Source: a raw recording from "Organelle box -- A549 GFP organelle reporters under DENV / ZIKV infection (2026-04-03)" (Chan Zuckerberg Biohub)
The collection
Live A549 human lung adenocarcinoma cells, each well carrying one GFP-tagged organelle marker, were imaged in 3D every 6 h on a spinning-disk confocal in two uninfected wells, a Dengue-virus well and a Zika-virus well, giving a time course of organelles and cell form under each condition. For this marker there are 9 Zika, 8 Dengue and 17 uninfected fields. Nobody chose this field for what it shows; it may be uneventful.

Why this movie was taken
It is one field of the Zika well, D4. Left: GFP-tagged RPL36, a ribosome marker, as a maximum projection that may not span the cells' whole depth (gamma 0.7, fixed contrast; brightest parts can saturate). Right: label-free phase, one plane. No channel reports which cells are infected. Four frames, at 0, 6, 12 and 18 h after the first; filming began a few hours after virus was added, dose not given. Scale 0.352 µm per pixel. Cells can move, divide or detach unseen between frames; bleaching, drift and focus are uncorrected. Fields of one well may overlap and are not independent replicates.

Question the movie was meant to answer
In a Zika-exposed well, do the distribution and brightness of the RPL36 signal, and the number, shape and attachment of cells, change or stay the same over 18 h?

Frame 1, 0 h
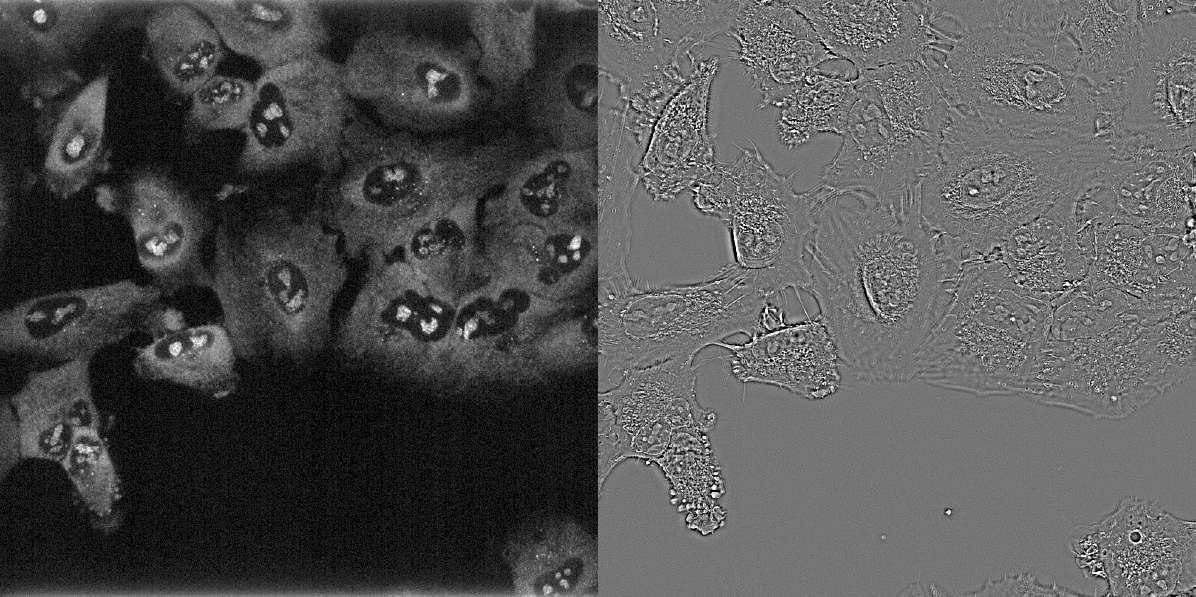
These A549 cells are running normal ribosome production, and the tagged protein marks both ends of that line. RPL36 belongs to the large ribosomal subunit: it is made in the cytoplasm, imported into the nucleus and assembled onto rRNA in nucleoli, and it leaves within pre-60S particles to join translating ribosomes. Nearly every nucleus accordingly holds one to several bright, irregular nucleoli in a dark nucleoplasm, suggesting that little RPL36 lingers between import, assembly and export, while the cytoplasm carries a diffuse, finely grained ribosome pool. A few cells also have small bright cytoplasmic puncta, of unknown identity.

Zika virus needs this machinery. From other work, its positive-strand RNA is translated by host ribosomes at the ER, where it also replicates, and infection can later stress or kill cells. The experiment asks whether nucleoli, ribosome pool or attachment change.

So far the cells are mostly attached and spread, forming a sheet with a thin lamella along its free edge and stress-fibre-like striations in phase. Smaller, compact cells look brighter, probably because they are thicker, though expression may differ. Several nuclei are lobed, and one narrow cell at the open margin has a blebbed end. Neither feature identifies infection, which may be early or absent in any given cell.

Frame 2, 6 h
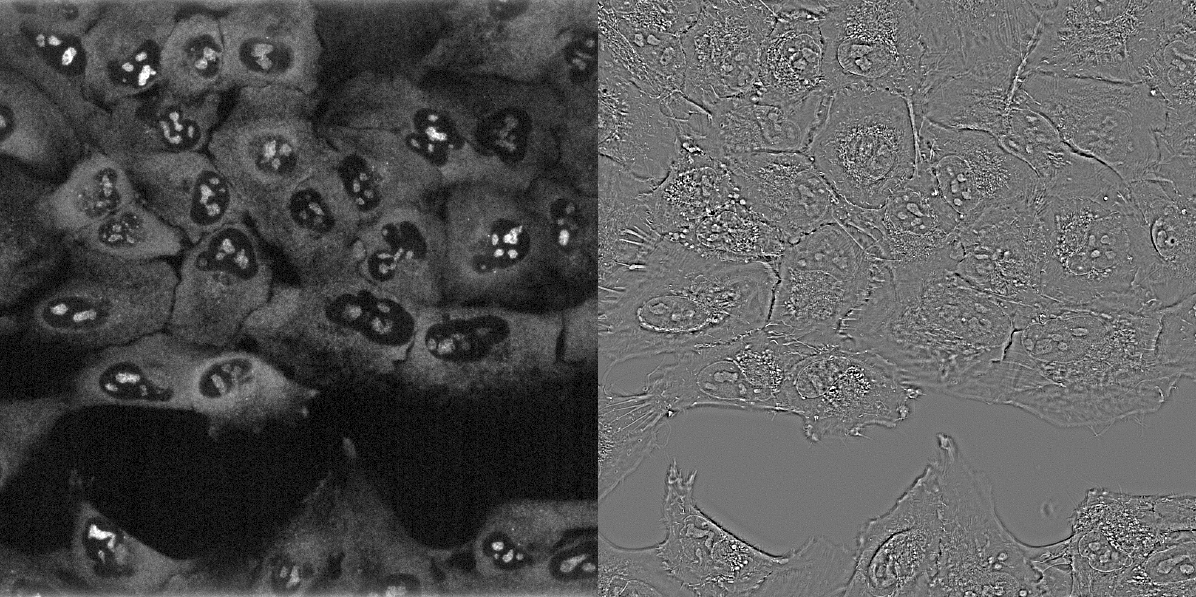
The cells are closing up into a continuous epithelial sheet, the opposite of what widespread virus-driven detachment would produce. Bare substrate falls from roughly a quarter of the field to an eighth, and most cells now meet along narrow, polygonal borders. Visible nuclei rise from roughly 23 to 30. Migration into the field, division or both could account for this; six-hour sampling cannot tell them apart, and most cells cannot be matched individually. One adjacent pair with similar brightness and small, scattered nucleoli could be recent daughters, but no mitosis is visible.

Ribosome production appears to continue in most cells: RPL36 still marks bright, irregular nucleoli in dark nucleoplasm and a diffuse cytoplasmic pool. Two large, lobed nuclei side by side at the free edge, recognisable from 0 h, are different. Their peak nucleolar RPL36 has dropped to about half, with little change in their cytoplasm. Less assembly there would do this, but so would flattening or a focus shift as these edge cells spread, and infection is unmarked. The blebbed marginal cell is no longer identifiable, so its fate is unknown. Cells below the remaining gap are attached and extend pointed processes. If Zika is replicating here, it has not visibly disrupted adhesion or most nucleoli.

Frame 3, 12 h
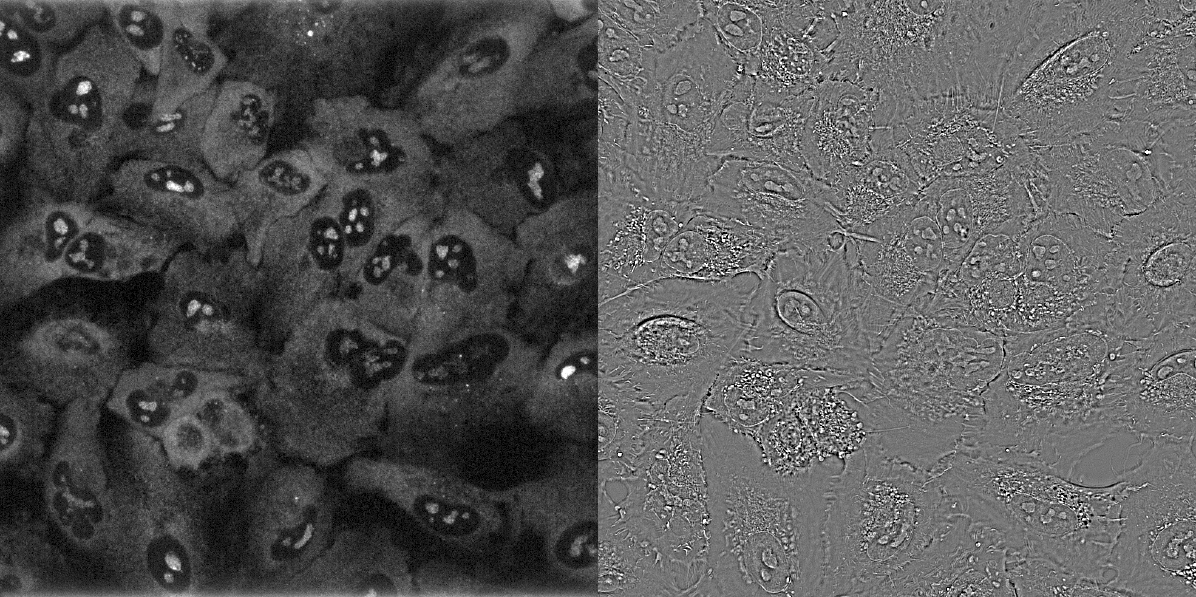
The sheet has largely sealed: cells from both sides now occupy the cell-free gap present at 6 h, leaving only small smooth patches. Visible nuclei number about 37. Spreading and migration probably closed the gap, with division possibly adding cells. In phase, attached cells fill several areas with little RPL36 signal, so dim there means thin or weakly expressing, not detached.

Beside the cell with a small separate nuclear body, where the bright marginal cell sat, lie two compact, adjoining, granular cells with knobbly margins. Their nuclei lack bright nucleoli. New daughters are one possibility: nucleoli disassemble in mitosis and rebuild in early G1, and the round, finely speckled nucleus of one cell fits that. The other shows only displaced dark patches, which fits less well. No mitosis was caught, and rounding from stress or infection, or nuclei lying partly out of the imaged depth, could look similar.

The two adjacent lobed nuclei dim further, to about a third of their 0 h nucleolar peak. Their cytoplasm has fallen too, so thinning or lower expression may explain this step. A third lobed nucleus beside them keeps its signal, and most other nuclei keep bright nucleoli. There is no general nucleolar loss or detachment.

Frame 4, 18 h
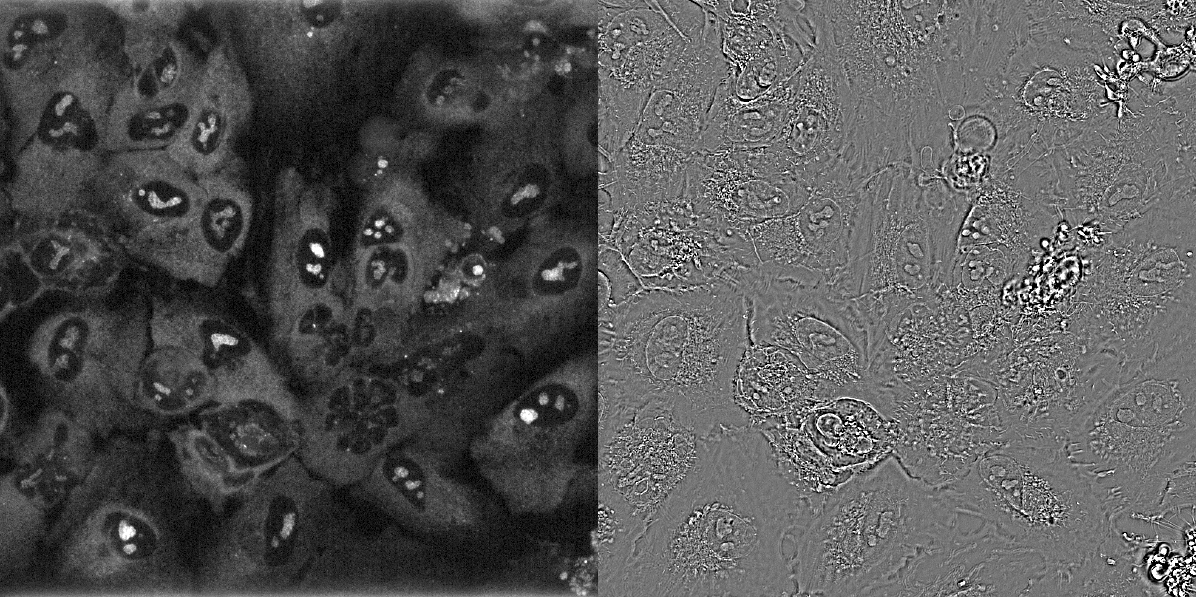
At least one cell has probably died, the first clear damage in this field. Granular, refractile clumps appear among attached cells and at two corners. The central clump combines bright RPL36 fragments with a small, rounded body holding one compact bright spot, resembling apoptotic breakdown with condensed ribosomal material. Another rounded, blistered body lies nearby. Zika could be responsible, but ordinary death, imaging stress or debris drifting in remain possible.

Of the two adjacent lobed nuclei followed so far, one has probably become a rosette of about ten small lobes with faint nucleoli; the other stays elongated and faint. A further cluster of small nuclear lobes lies beside them. Failed chromosome segregation, with envelopes reforming around separate chromosome groups, is one route; deep lobulation of an interphase nucleus is another, and no mitosis was caught.

At the compact pair's likely site, a ragged, granular body now sits in a wide RPL36-poor space inside a bright cytoplasmic rim, with a narrow nucleus pressed to one side and refractile rings in phase. This looks most like one cell enclosed in another or a large vacuole, and weakens the newborn-daughter reading. Most other cells remain spread, with distinct nucleoli and a cytoplasmic ribosome pool: damage is patchy, not general.

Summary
A549 cells make RPL36 in the cytoplasm, assemble it into large ribosomal subunits in nucleoli, and export those subunits for translation, which Zika also depends on. At 0 h, attached cells bordering open space carried bright, irregular nucleoli and a diffuse cytoplasmic ribosome pool. By 6 h, bare substrate had shrunk from about a quarter to an eighth of the field and visible nuclei rose from about 23 to 30; migration, division or both could explain this. By 12 h, cells occupied nearly all the space, with about 37 nuclei. Two adjacent lobed nuclei, followed from 0 h, lost about half their peak nucleolar RPL36 by 6 h and about two-thirds or more by 18 h, when one had probably become a rosette of lobes. A compact pair lacking bright nucleoli appeared at 12 h; at 18 h its likely site held a granular body apparently enclosed within another cell or a vacuole. At 18 h, refractile clumps, one containing bright RPL36 fragments, indicate probable local cell death, though drifting debris is possible. Most cells stayed spread, with nucleoli and cytoplasmic ribosomes in their usual arrangement.

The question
Partly answered. RPL36 distribution and nucleolar brightness stay broadly the same in most cells, with exceptions in the dimming lobed pair, the compact or enclosed cells, and the fragments and rosette at 18 h. In the pair, cytoplasmic signal also falls after 6 h, so thinning may contribute; saturation, thickness and focus limit other comparisons. Cell number rises through 12 h without a clear later rise, and the field becomes covered. Attachment is mostly retained, but clumps and rounded bodies appear at 18 h. Three uninfected fields also fill in, contain some lobed nuclei and show occasional refractile clumps, so none of these is specific to Zika. Rosette-like, many-lobed nuclei appear in another Zika field but were not seen in those three; this is suggestive only, since fields of one well are not independent and infection is unmarked. Slow killing would be unsurprising: in low-dose infections, normal A549 cells kept their confluency for six days (PMC7349056).

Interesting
1. A lobed nucleus with dimming nucleoli probably became a rosette, while a lobed neighbour kept its form and brightness. Zika produces multilobed nuclei by mitotic catastrophe in human neural progenitors, but far less in the other cell lines tested (PMC9093132), and lowers nucleolar signal in neural cells (PMC5709411). The shape and dimming are clear; the cause is not. Imaging DNA and tubulin every few minutes, then staining viral antigen in infected and uninfected wells, would test this.

2. The body at 18 h with a clear surround and a nucleus pressed aside resembles entosis, in which the outer cell's nucleus is bent round a vacuole holding the inner cell (PMC10907354). Vacuolation is an alternative. A neighbouring nucleus curves round an RPL36-containing area; Zika replication vesicles can cluster on one side of the nucleus in A549 cells (PMC13288479), so that too is possible. My confidence is low. Full-depth imaging with membrane, ER, NS3 and double-stranded RNA labels would separate these.

3. Bright RPL36 persists in fragments and a compact spot at 18 h, perhaps nucleolar material condensed during death. My confidence is moderate for death and low for the spot's identity. Fibrillarin, DNA and cleaved-caspase-3 staining would help, with viral antigen to distinguish infected from bystander death.

